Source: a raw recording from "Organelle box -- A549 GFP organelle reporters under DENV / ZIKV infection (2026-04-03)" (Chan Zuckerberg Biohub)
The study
Live A549 human lung adenocarcinoma cells, each well carrying one GFP-tagged organelle marker, were imaged in 3D every 6 h on a spinning-disk confocal in two uninfected wells, a dengue-infected well and a Zika-infected well. Filming began a few hours after virus was added to the infected wells; no dose is given.

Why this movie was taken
It is one uninfected control field (well B5) from a set of fields with the same marker, layout and fixed contrast, for comparison with infected wells. It was not chosen for what it shows. Left: GFP-tagged GOLGA2, a Golgi apparatus marker, as a maximum projection that may not span the whole cell depth, reduced in size, gamma 0.7; the brightest parts can saturate. Right: label-free phase of the same field, one plane, reconstructed from brightfield. Four frames, at 0, 6, 12 and 18 h after the first; 0.352 µm per pixel. Cells can move, divide or detach unseen between frames. Bleaching, drift and focus are uncorrected. Machine-predicted nucleus and membrane channels are not shown. Fields of one well may overlap and are not independent replicates.

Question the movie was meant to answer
Without virus, what do the GOLGA2 signal and the cells look like over 18 h, and does anything change?

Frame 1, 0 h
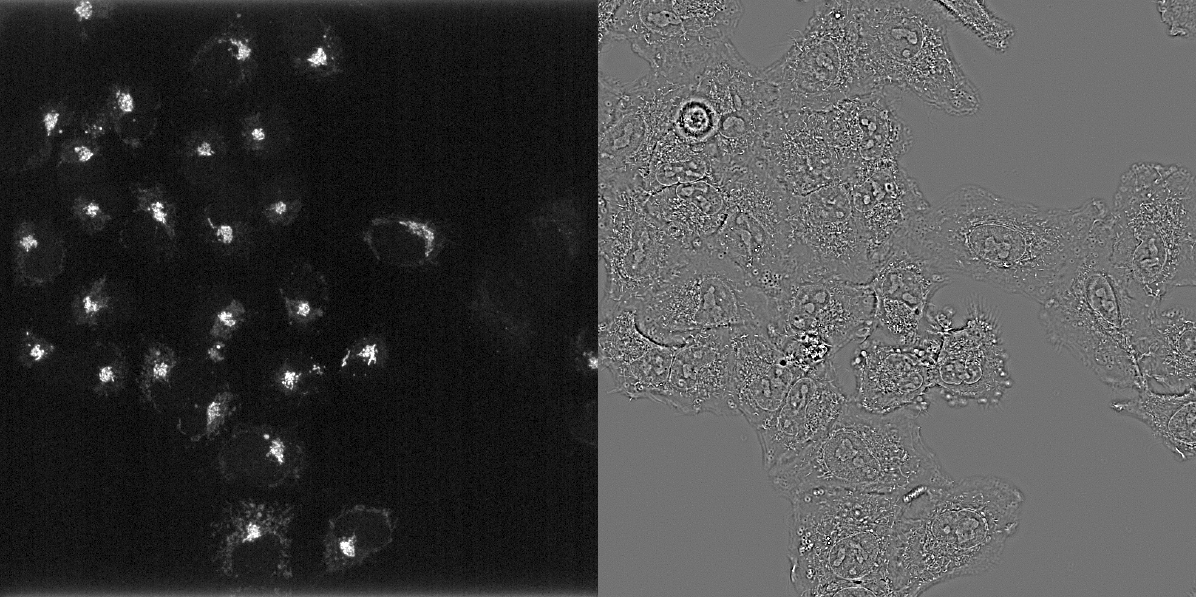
These uninfected A549 cells, a lung adenocarcinoma epithelial line, keep their Golgi gathered as a compact organelle beside the nucleus, the usual interphase arrangement. GOLGA2 (GM130) is a matrix protein on the cis face, where cargo arrives from the ER. From other work, it helps tether incoming vesicles and link stacks into a ribbon, while dynein gathers the stacks along microtubules toward the centrosome. The ribbon is dynamic and comes apart at mitosis. Flaviviruses mature through this secretory pathway, so this well sets the baseline of Golgi shape and cell behaviour against which infected wells can be judged.

At the start, most labelled cells hold one compact, knotted GOLGA2 cluster. A spread cell reaching across the gap between the main sheet and a smaller group instead drapes its Golgi along the nucleus for about 15 µm. In RPE1 cells the Golgi is compact in G1 and extends along the nuclear envelope through S and G2 (PMC7290758), so cell-cycle stage may explain this as well as spreading. A few cells have small outlying pieces. Fainter signal around several nuclei and through some cytoplasm may be reporter in the ER or cytosol, or autofluorescence. Two cells across the gap show only a faint perinuclear haze, through low expression or a Golgi outside the projected depth.

Phase shows a mostly flat sheet with free edges to spread into. One cell is round, either mitotic or dying, and a few beside a small gap have granular, blebbed or spiky margins, perhaps from retraction or stress.

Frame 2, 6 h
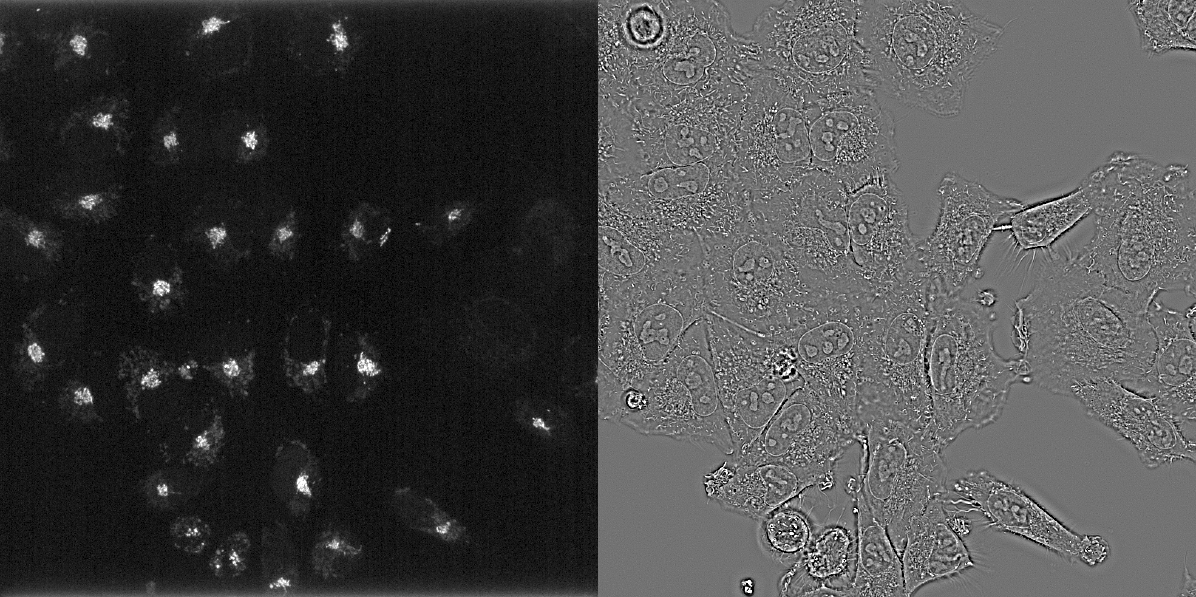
The uninfected cells are dividing, and one pair appears to be caught finishing cytokinesis. In place of the spread cell with the draped Golgi lie two smaller cells joined by a taut thin bridge, probably its daughters. Each has a main Golgi cluster on the far side of its nucleus. The left cell also has a bright GOLGA2 streak facing the bridge, and its partner has a small speck there. In other mammalian cells, the re-forming Golgi makes a larger ribbon by the centrosome and a smaller one near the midbody, which later fuse (PMC4679863). A bridged pair in another uninfected field shows the same mirrored arrangement, so division fits better than migration.

At the lower edge, two touching round cells carry GOLGA2 as several separate spots, whereas flat cells keep a compact juxtanuclear cluster. They are most likely also new daughters rebuilding the Golgi: elsewhere, CDK1 phosphorylates GM130 at mitosis, releasing p115 (PMC9263219), and dephosphorylation at mitotic exit lets the ribbon re-form. Stressed or detaching neighbours remain possible for this pair.

The cells beside the small gap have flattened and closed it, which weakens the earlier stress reading. One "outlying Golgi piece" noted earlier stays with a granular body in phase, so it is probably debris or an engulfed remnant, possibly autofluorescent.

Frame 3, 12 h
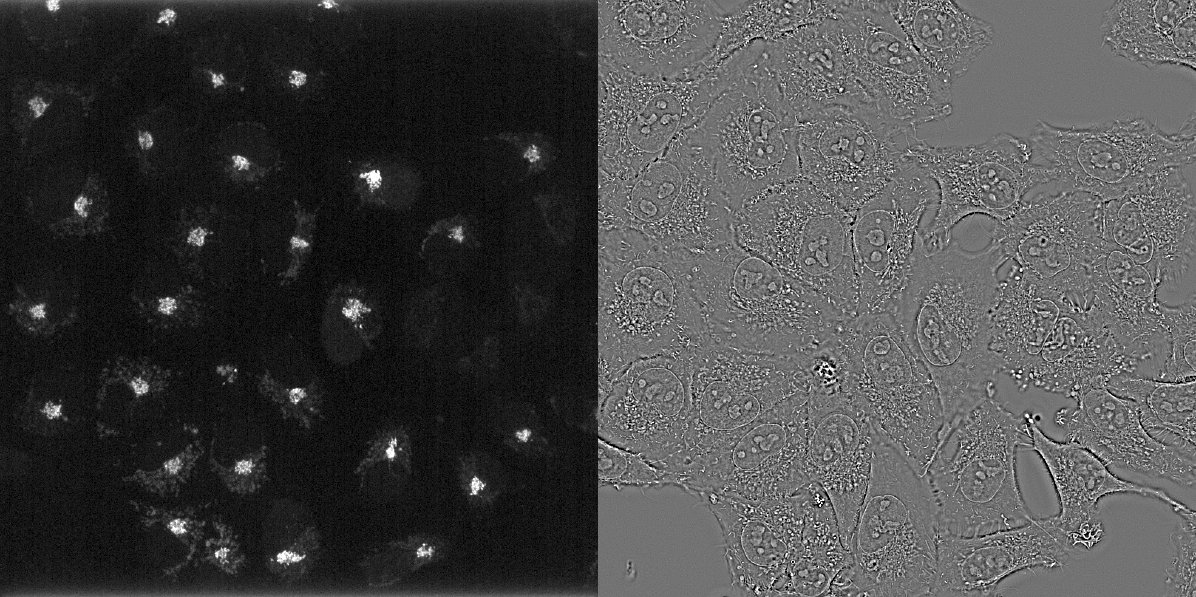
Cells that were dividing now hold consolidated Golgi while the uninfected sheet spreads. The round pair at the lower edge has probably become two of the flat cells now there, each with one juxtanuclear GOLGA2 cluster and a fainter reticular fringe. That supports mitotic exit over dying or detaching cells, although six hours leaves identity uncertain. Regrown microtubules and dynein probably drew the scattered pieces together, as in other mammalian cells. Where the bridged pair lay, the cells now have one main cluster each and the separate streak is gone, as expected if the midbody-side ribbon joined the main one, though identity is again unproven.

The low-signal cells have apparently divided too. Two dim cells lay across the gap at 6 h; four dim nuclei now lie there as two close pairs, one pair overlapping. Division is the simplest reading, although dim neighbours could have moved in. All four keep only the same faint perinuclear haze, which favours low reporter expression passed to daughters over injury. The lower pair still has a granular, blebby margin toward the remaining gap, perhaps because it is still respreading.

Neighbouring cells have advanced into the central gap and largely bridge it; cells now cover about 88% of the field, against 76% at 6 h. One broad, smooth cell stretches across with its Golgi still compact, so spreading does not by itself break up the organelle. The granular body keeps its signal.

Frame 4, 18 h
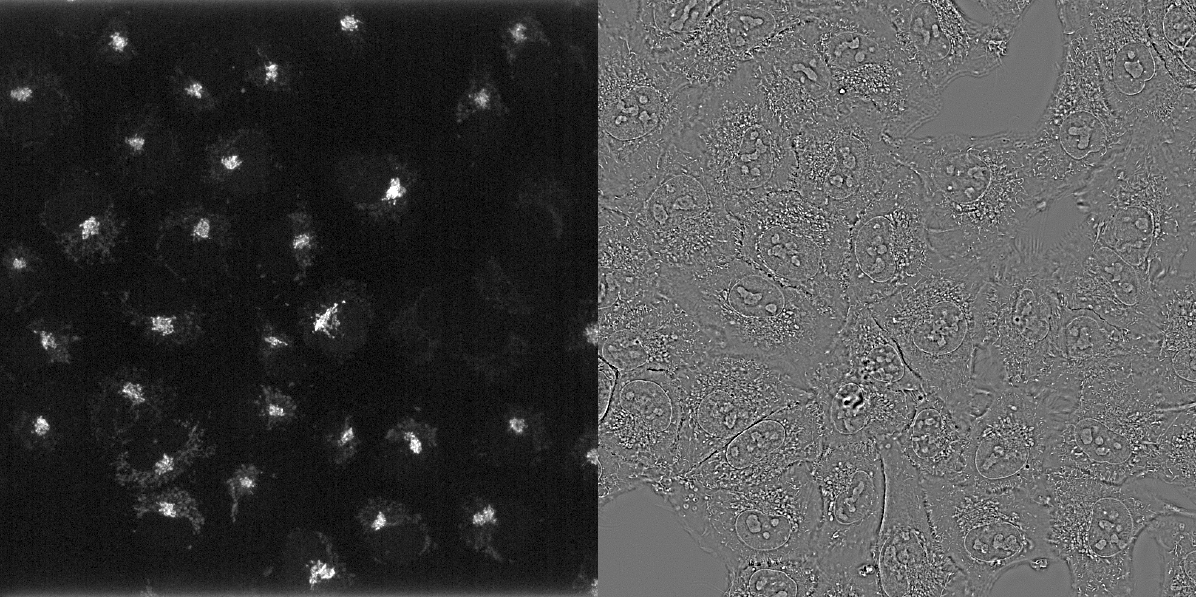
The uninfected sheet continues to close its gaps while its Golgi stays compact and juxtanuclear. Cells from both sides now meet across most of their front and cover about 93% of the field, leaving a narrow slit and a smaller upper opening, so Golgi-bearing cells remain motile and adherent.

In the centre, four small cells with four Golgi clusters occupy an area where two larger cells were prominent at 12 h. Their nuclei are also smaller, roughly 140 to 210 µm² against 240 to 275 µm², which supports division, with each daughter already holding a single reassembled cluster; mitosis was not captured and neighbours could have moved in. An irregular vacuole-like structure, probably the granular body, now lies over the nucleus of one of these cells. It has almost no signal of its own: the nearest GOLGA2 cluster lies several micrometres away, with the fringe of an ordinary Golgi. The remnant has perhaps been taken up and degraded, or the two structures may be different.

The broad bridging cell's Golgi has lengthened from a knot about 9 µm across to a streaked, branching ribbon about 13 µm long, and its nucleus has grown from about 270 to 350 µm². In RPE1 cells the Golgi extends along the nucleus in S and G2 (PMC7290758), so progress toward division could explain this, as could the cell's change of shape. The four low-signal cells remain dim and intact, and the lower two have flattened and moved apart. Over 18 h, this field shows growth and rearrangement without lasting Golgi dispersal.

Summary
Uninfected A549 cells keep their Golgi as one compact organelle beside the nucleus while they spread, move and divide. In other mammalian cells, GOLGA2 helps tether vesicles at the cis face, and dynein gathers the stacks toward the centrosome. At 0 h most labelled cells held one compact cluster, one spread cell draped its Golgi along the nucleus, and cells covered about two thirds of the field. At 6 h two smaller cells lay in that spread cell's place, joined by a thin bridge, each with its main Golgi away from the bridge and a small extra piece facing it: most likely sisters late in cytokinesis, since the re-forming Golgi is known to make a second, smaller ribbon near the midbody (PMC4679863). Two touching round cells carried GOLGA2 as several spots, probably also new daughters. By 12 h the cells in both places had one main cluster each, two dim cells had apparently become four, and the central gap was largely bridged. By 18 h cells covered about 93% of the field. Four small cells, each with one cluster, lay in the centre where two larger cells had been prominent, and the bridging cell's Golgi had lengthened into a streaked ribbon. Lineage is inferred, because no cell was followed through mitosis.

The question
Partly answered. All four frames show that, in most labelled cells, GOLGA2 stays a compact juxtanuclear cluster, without obvious lasting dispersal. Total cluster signal is about the same at 0 and 18 h, while clusters rise from roughly 25 to 31 and the typical cluster is about a quarter dimmer, mostly from 0 to 6 h. Sharing the Golgi between daughters could explain this, but bleaching, focus and saturation are not excluded. The cells do change: the sheet spreads from about 66% to 93% of the field. Split Golgi in the round and bridged pairs at 6 h is no longer evident at 12 h, so it was probably transient. Golgi shape varies too, as in the draped ribbon at 0 h and the streaked one at 18 h, so neither shape nor brief splitting alone would indicate infection. Six-hour gaps leave identities uncertain, incomplete depth limits measurement, and one field cannot represent the well or show viral effects.

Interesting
First, dim cells stay dim yet intact through 18 h, and two at 6 h became four, in two close pairs, by 12 h. Low expression passed on through division, perhaps from a silenced reporter, is the likeliest reading; moderately sure. Dim cells also occur in another uninfected field. Anti-GM130 staining with full-depth imaging would separate low expression from a missing or out-of-range Golgi.

Second, some cells, notably a lower group at 12 and 18 h, have a reticular fringe around the main cluster. It could be GOLGA2 on peripheral Golgi or ER-to-Golgi membranes, excess reporter on ER, or autofluorescence. The fringe is clear, its identity uncertain. Co-staining with ERGIC-53 and calnexin, plus cells lacking GFP, would help.

Third, extended Golgi may mark cells approaching division. The draped cell at 0 h was probably replaced by a bridged sister pair at 6 h, and the bridging cell's Golgi lengthened from about 9 to 13 µm between 12 and 18 h as its nucleus enlarged. RPE1 Golgi extends along the nucleus in S and G2 (PMC7290758). Cell spreading is the rival, but at 12 h this cell was already broad with a compact Golgi; two cells give low confidence. Full-depth imaging every few minutes with a cell-cycle reporter, on adhesive patterns of different sizes, would separate the two.

